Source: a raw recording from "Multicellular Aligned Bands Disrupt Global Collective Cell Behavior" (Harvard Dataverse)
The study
The authors confine primary pig aortic valve interstitial cells to circular collagen islands, nominally 400 µm across, microcontact-printed on polyacrylamide gels of about 20 kPa, and follow the cell groups in culture. The cell type is inferred from the paper; the files are unlabelled.

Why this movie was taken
It is one of a series of untreated islands imaged about daily on culture days 1-4, collected to follow many islands under standard conditions (DMEM, 10% FBS). Islands 5-1 and 5-2 were cropped from one camera field. Grey is 10x phase contrast, with no fluorescent marker shown; about 1 µm per pixel (inferred). The four frames are at 0.0, 27.5, 50.8 and 80.1 h; the first is about 24 h after seeding. Per the paper, medium was changed every 48 h and a caspase dye (not shown) was added before imaging. The island was relocated and cropped at each visit, so focus, contrast and position vary, and single cells cannot be followed between frames. Black margins lie outside the camera field. Each frame was divided by its smoothed background, then given one fixed contrast.

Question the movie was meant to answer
How do the number, shape and arrangement of cells on a confined circular island compare from day to day over four days of culture?

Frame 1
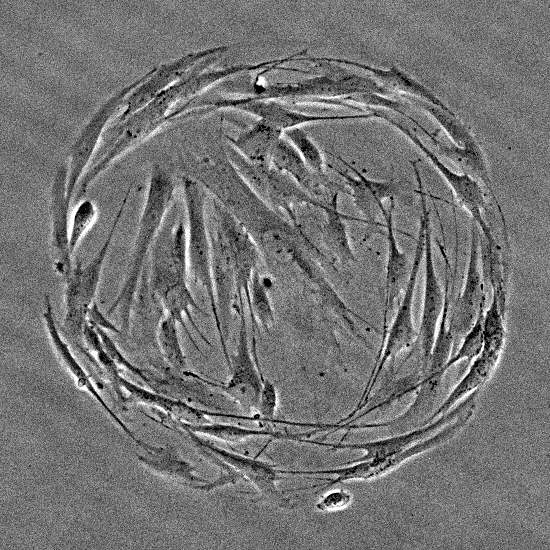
Valve interstitial cells are the fibroblast-like cells that maintain the collagen-rich matrix of the aortic valve leaflet. In culture, stiff substrates and serum are known to push them toward a contractile, myofibroblast-like state. Here they should grip printed collagen through integrins and pull on a gel of about 20 kPa through actomyosin, while bare polyacrylamide around the island offers little adhesion. Each cell's shape therefore reflects its own tension, its neighbours and the boundary. Daily visits will test whether the group fills in, thins out or realigns over four days.

About a day after seeding, the cells have attached and spread into a disc, but they have not formed a closed layer. At the rim, slender spindles overlap several deep and bend along the edge, probably because a cell that meets the adhesive limit can elongate only along it. Inside, broader, flatter cells and long tapering processes run across the island, many of them steeply inclined to the nearby rim, with thinly covered or open patches between them. Order is thus strongest at the boundary. Two compact cells with bright halos are poorly spread and could be loosely attached, dividing or dying. One lies inside the left margin; the other lies outside the spread cells at the lower margin, yet still on the circle traced by the rest of the rim, so it is probably on printed collagen that spread cells have not yet covered. Phase contrast cannot show whether the spread cells are activated.

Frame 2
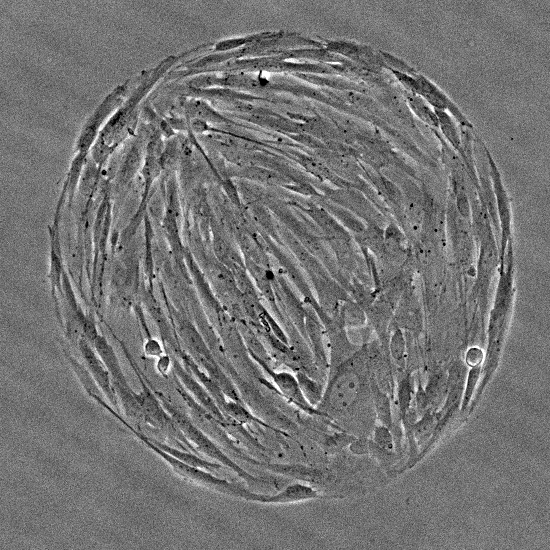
The valve cells have filled the island and turned a loose scatter into a nearly continuous, crowded sheet. Many more narrow bodies now lie side by side where open patches were, so cell number has probably risen through serum-driven division. Further spreading or late attachment could contribute, but bare gel makes immigration unlikely.

Crowding has also carried order inward: interior cells form parallel streams that fan out from near the upper-left rim and run toward the lower right, while rim cells still follow the edge. The diagonal bias was already present at 0 h, so newcomers probably adopted it by aligning with neighbours. Elsewhere, spindle cells confined to discs often form two misfit points near opposite edges. The fan's apex resembles one; the disordered lower-right patch, with a broad, flat cell whose large nucleus is visible, may be the other.

Two adjoining rounded cells at lower left could be new daughters, though loosening or dying cells would look similar, as would the round cell by the right rim.

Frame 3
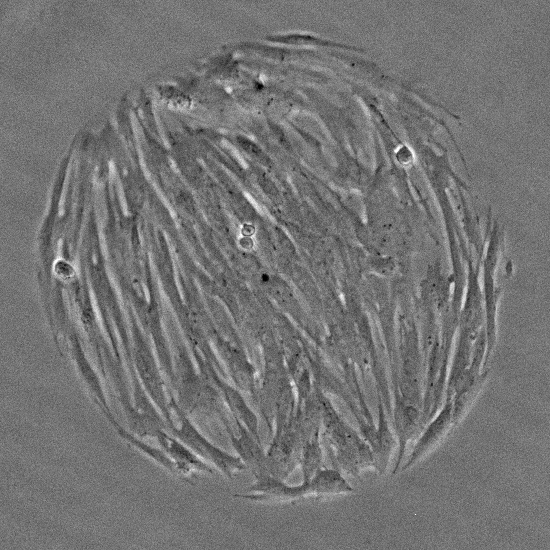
By the third imaging day (about 51 h by the acquisition times), the valve cells have reorganised a sheet that was already nearly full. Long, straight streams now run from the upper-left rim to the lower rim, and those on the flanks curve with the boundary. Interior alignment has risen (about 0.74 to 0.88 on a scale where 1 is perfectly parallel) with little turn of the axis. Crowded spindle cells probably reach this state by sliding and turning until neighbours match, helped by actomyosin tension along their length.

The broad, flat cell at lower right is no longer evident, and elongated cells occupy its patch. The second misfit now seems to lie at the lower rim, where streams converge. Flatter, less ordered cells remain right of centre.

The rim has paid for this order. The cells that ran along the upper-left edge at 27 h are no longer evident; streams now end there almost head-on, and the ragged margin has stepped back in places by roughly 10-20 µm. The lower margin is ragged too. Tension pulling on attachments, loss of rim cells or both could explain this. The earlier rounded pair is gone; a new central pair and isolated round cells suggest continuing division, death or both. Softer focus prevents a reliable count.

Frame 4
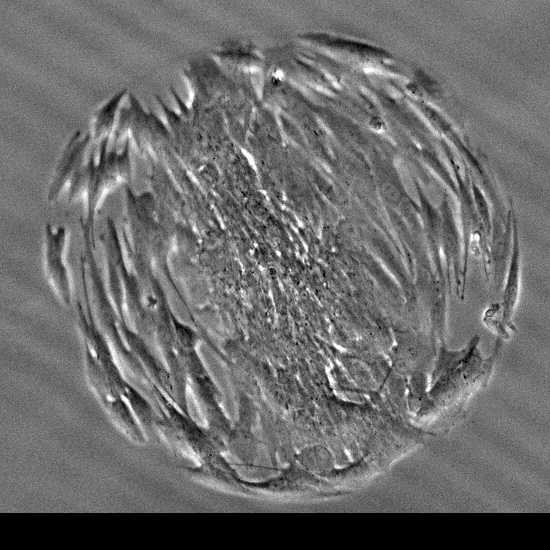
The valve cells no longer hold an even sheet: over about 29 h the edge and flanks have opened while the centre has kept its alignment. Spindles on both sides are now separated by smooth patches. One inside the right rim is as featureless as the bare gel, so cells there have probably drawn apart or gone; others may hold very thin cells, and blurred halos exaggerate them. Coverage loss is therefore local, and a fall in cell number is possible but unproven. The ragged upper-left rim has become a notch some 25-30 µm deep with pointed, scalloped edges, as expected when a contractile layer hangs from a few remaining attachments. Actomyosin tension pulling cells off their anchors, cell death, or both could explain this; in other valve-cell cultures, layer contraction on stiffer substrates has been linked to apoptosis [PMC10778193]. Irregular bodies at the right rim could be dying or detaching cells.

The diagonal axis persists as a granular central band, where cells may be layered, stressed or depositing matrix. The band is sharp while the flanks and notch are blurred, so the group may no longer lie at one height, although gel tilt is possible. The streams that converged on the lower rim have given way to broad, flat cells and a curved edge band, so the misfit placed there was probably not stable. A broad, polygonal cell has reappeared at lower right, perhaps spreading as crowding eased.

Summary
Valve interstitial cells pull on the matrix they hold, so their pattern reflects adhesion, actomyosin tension, crowding and the island's edge. At 0 h, about a day after seeding, spindles followed the rim around a sparse interior that already had a diagonal bias. By 27.5 h the cells had nearly filled the disc, probably mainly by division, and lay side by side in streams fanning from the upper-left rim. By 50.8 h (labelled 53 h) the streams were longer and straighter and converged on the lower rim, while rim-following cells had gone from the upper-left edge, which had begun to step back. By 80.1 h local openings had appeared in both flanks, a scalloped notch some 25-30 µm deep cut into the upper-left rim, and a granular band kept the diagonal axis. The group thus filled its island and became ordered; its edge and flanks then partly broke up while the centre stayed aligned. Contractile detachment, death or both could explain the loss. Phase contrast shows neither force nor the myofibroblast state.

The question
The movie answers this partly. Arrangement is clearest: rim-following cells with scattered interior spindles (0 h), a fan of streams (27.5 h), long converging streams (50.8 h), then a diagonal band with gaps in the flanks (80.1 h). Interior alignment rose from about 0.66 to 0.74 and 0.88 (1 is perfectly parallel) and was no lower at 80.1 h, while alignment with the rim fell from about 0.94 to 0.65. Shape changed less consistently: slender spindles dominated when the island was crowded, and broad, flat cells were evident at 27.5 and 80.1 h. Cell number probably rose from 0 to 27.5 h and was uncertain afterwards; the openings at 80.1 h allow a fall but do not prove one. Overlap, changing focus and the lack of a nuclear marker prevent counts. Daily gaps hide individual division, death and movement, and one island cannot show what is typical.

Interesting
1. The diagonal axis outlasted filling and local thinning, staying within about 10 degrees throughout. Neighbours or deposited matrix could store orientation, or the print or gel could be anisotropic. Persistence is fairly certain here; its cause is not. One sister island (9-1) also kept its axis, but another (4-2) turned by tens of degrees while filling, so early bias does not always win. Compare axes across many islands, then remove the cells, image the remaining matrix and reseed.

2. The notch opened near the earlier fan apex, where the margin was ragged by 50.8 h. In sister island 9-1 a notch also opened at the fan apex by 80.1 h; in 4-2 the rim over the fan clumped and a gap appeared beside it. A misfit in alignment may concentrate tension or weaken attachment, although a printing flaw is possible. Fairly confident in the location, low confidence in the mechanism. Map orientation, traction and printed collagen across many islands, with and without blebbistatin.

3. Broad cells with large, rounded outlines, roughly 30-35 µm across and probably nuclei, appeared at lower right at 27.5 h, and there and near the lower rim at 80.1 h. They could be polyploid, senescent or activated, or simply flattened where crowding is low. Confident about the shape, unsure of identity. Measure DNA content, EdU uptake, senescence-associated β-galactosidase and α-smooth muscle actin.

